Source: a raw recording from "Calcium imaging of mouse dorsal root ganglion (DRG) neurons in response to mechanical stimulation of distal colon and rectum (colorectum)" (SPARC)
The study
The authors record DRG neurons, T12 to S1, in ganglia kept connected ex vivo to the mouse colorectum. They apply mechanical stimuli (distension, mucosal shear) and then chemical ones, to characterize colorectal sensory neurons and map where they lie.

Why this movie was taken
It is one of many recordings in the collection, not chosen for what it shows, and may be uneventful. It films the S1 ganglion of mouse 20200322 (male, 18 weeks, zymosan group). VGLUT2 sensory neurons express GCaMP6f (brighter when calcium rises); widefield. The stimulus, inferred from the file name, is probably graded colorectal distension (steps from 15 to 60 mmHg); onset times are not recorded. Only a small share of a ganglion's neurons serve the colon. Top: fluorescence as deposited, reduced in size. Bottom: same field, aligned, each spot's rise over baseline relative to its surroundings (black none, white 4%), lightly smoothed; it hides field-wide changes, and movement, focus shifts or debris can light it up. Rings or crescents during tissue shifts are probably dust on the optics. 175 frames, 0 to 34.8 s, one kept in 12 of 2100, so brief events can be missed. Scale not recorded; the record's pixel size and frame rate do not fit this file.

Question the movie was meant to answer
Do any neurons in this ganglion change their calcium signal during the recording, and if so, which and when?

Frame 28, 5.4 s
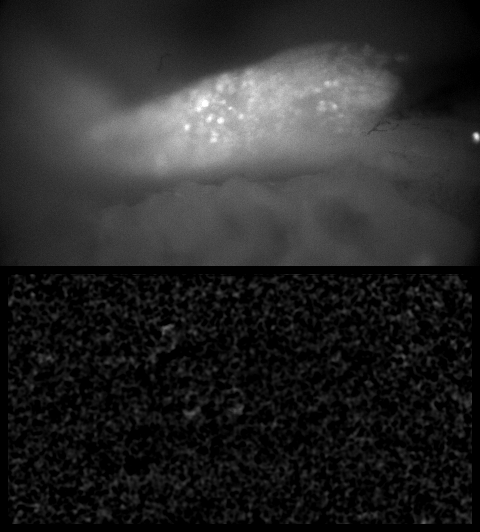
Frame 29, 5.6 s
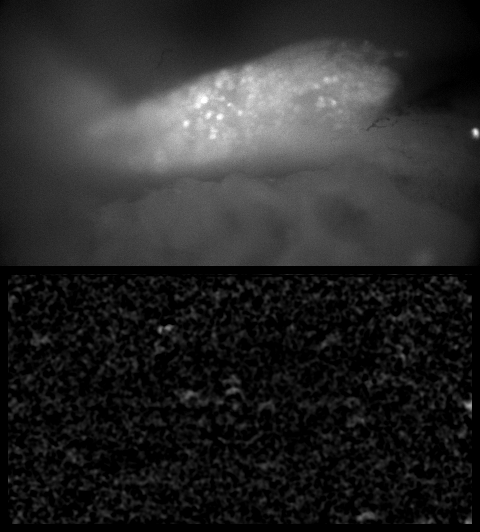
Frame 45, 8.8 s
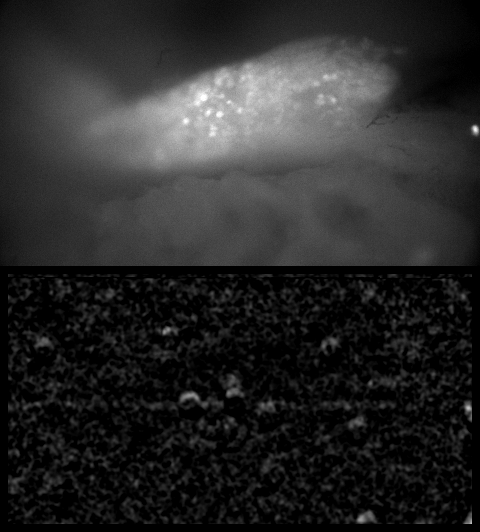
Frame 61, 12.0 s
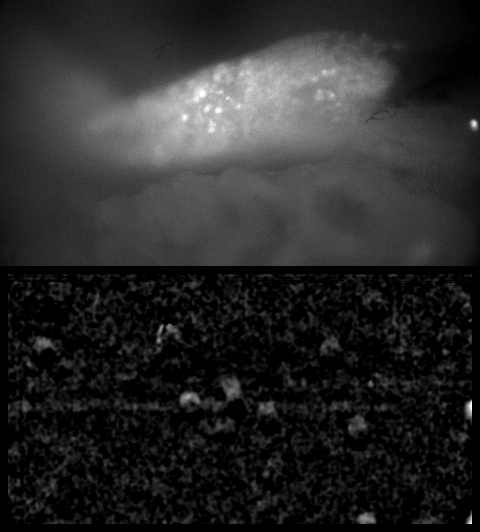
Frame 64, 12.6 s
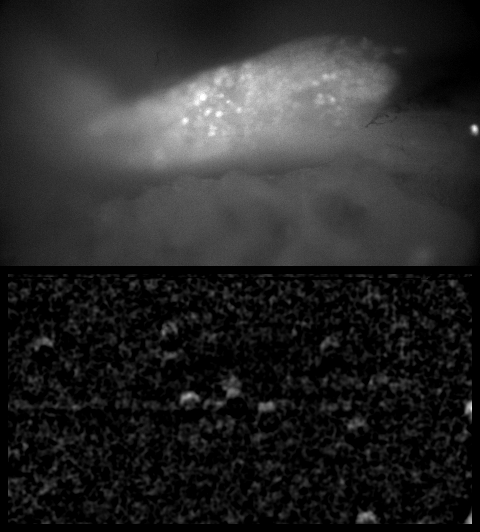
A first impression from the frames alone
One S1 neuron raises its calcium at the first probable stretch and stays raised for about 30 s, through the gaps and for 5 s after the last release. Frames: followed in place, the cell is flat to 4.6 s, rises from 5.0 s to about 7.5% by 6.2 s and sags to about 3% by 10.2 s. It then rises again and is still above 6% at 34.8 s. In the rise map its place is a dark disc before 5 s and a rounded patch later. At 20-22 s the tissue is back near its starting position, yet the cell is clearly brighter than at rest. Known: GCaMP6f in DRG somata usually recovers in 1-2 s, so this is unusually long. Inference: continuing discharge or after-discharge, perhaps sensitized by zymosan, or slow calcium clearance. The cell did sag by more than half within 4 s in the first step, which argues against clearance that is always slow.

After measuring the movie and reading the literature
One sacral sensory neuron stays bright after stretch
In one recording, one sensory neuron in a mouse sacral ganglion brightened as the gut was probably first stretched and was still brighter than its surroundings 5 seconds after the last apparent release; continued firing is likely but was not tested.

This is one cell in one recording. No pressure record, nerve recording, conduction block or repeat distension was available, so firing, trigger and cause are untested.

What is seen: a blurred neuron at the lower margin of the tapered end of an S1 ganglion is flat for 4.6 s against its surroundings, rises to about 5.5% by 6.2 s, sags to about 2.5% at 10 s, climbs again, and stays 4.4-5.5% above baseline from about 15.6 s to the end at 34.8 s.

The signal is unlikely to come from processing. With tissue back at its starting position at 20-23 s the cell is 5% brighter; at the end, none of 1512 other positions changes by more than 0.85%. The disc moves with the tissue, and simulated blur or 2 px misregistration cannot produce it. I measured the deposited fluorescence panel, not the rise map. It is reduced in size and keeps one frame in 12, which could hide single spikes and steps shorter than 0.2 s but would not create a 30 s rise. The late part does rely on correcting for bleaching: uncorrected, the cell ends only about 1% above its start while its ring has fallen 3-4%.

Tissue jumps suggest 5-s steps from about 5.2, 11.8, 18.3 and 24.8 s (inferred), like the paper's protocol. The first rise begins in the same frame as the first tissue creep. Coupling then weakens: 2 of 4 onsets are followed by a rise, 0 of 4 releases by a drop, and a large rise comes in mid-step at 15.2-15.6 s.

Slow clearance alone fits poorly. The same cell fell with a time constant of about 5 s in the first step and 1.9 s at the start of the shear recording, where it then stayed flat. Yet it declines only slowly from 18.6 s (81 s), and plateaus after long spike trains are reported, so a load-dependent plateau remains possible.

I favour recruitment near the first step followed by continued firing (about 55%). Spontaneous activity coinciding by chance (25%) is the main rival: the cell was already raised when the shear movie began, and slow waves occur in a saline T12 cell and a zymosan T13 cell. Nothing here tests zymosan.

Nearest is PMC6513768, from the same laboratory, with recovery usually within 1-2 s and summation above 0.5 Hz. What is left as new is one S1 cell that outlasts the last apparent release. The source paper's text read does not describe it; its figures were unavailable. Ongoing DRG activity and maintained afferent firing during stretch are known.

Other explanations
1. Ongoing (spontaneous) activity whose first bout fell on the first step by chance: about 25%. For: 2 of 4 onsets and 0 of 4 releases have an effect; mid-step rise; raised state at the start of the shear movie; slow waves in other ganglia, one of them saline. Against: 4.6 s of quiet, then onset in the same frame as the tissue creep. One coincidence in one trial cannot exclude chance.
2. Slow calcium recovery or indicator saturation after a large load: about 15%. For: the signal levels off only after the second rise and then declines slowly (81 s); PMC6709205 reports altered shapes, including a plateau in the decay, after more than 50 spikes. Against: the same cell fell within seconds at other times, but from smaller or earlier rises, so a load-dependent plateau is not excluded. The true load is hidden by out-of-focus haze.
3. Focus, motion, dust, or an error in the bleaching correction: about 3%. For: the late elevation is small without the ring correction. Against: 1512-position comparison, matched-position frames, blur and shift simulations.
4. Traction or injury from the moving preparation: about 2%. For: displacement of about 16 px. Against: onset before the gross shift; no other cell seen to do it.

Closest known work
Nearest: PMC6513768 (opened, part read). Same laboratory and preparation, distension-evoked GCaMP6f in single colorectal somata, S1 included (8.3% of 791). It says fluorescence usually returns to baseline in 1-2 s and builds up above 0.5 Hz. Left as new: one S1 cell whose signal outlasts the last apparent release by at least 5 s; I found no description of that in the parts read.
PMC7991386 (opened): same method; same difference.
PMC3791392 (opened, passages): maintained stretch drives continuous calcium transients in rectal afferent endings. Differs: endings, stretch never released, no transients in slack colon.
PMC11017743 (opened, passages): spontaneous calcium activity in L4 DRG neurons, predicted in 10.2% in controls and 31.5% one day after CFA. Differs: somatic nerve, GCaMP6s, no distension.
PMC6709205 (opened, passages): plateau in GCaMP6s decay after more than 50 spikes in parvalbumin DRG neurons. Relevant to the clearance rival.

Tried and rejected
Dust: the disc moves on the camera with the tissue. Focus or motion: blur and shift simulations and matched-position frames cannot give 4-5%. Uneven local motion as cause of the sag at 10 s: the disc lies up to 5 px off in the global registration, but recentring keeps the sag. My masked local registration followed too little of this motion (slope 0.08 against about 0.36 estimated from disc centroids), so I relied on fixed-slope recentring. Automatic detection in the T12 movie first failed on a mask error and was redone. Run on the main movie, the same detector also listed nine other spots that follow tissue displacement, two with long runs above half maximum (14-19 s); I treat them as motion at edges and bright cells, judged from their traces, not separately tested. Zymosan as cause: not testable. Literature searches for after-discharge in colorectal afferents gave no direct match; weak evidence of absence. All 10 searches used.

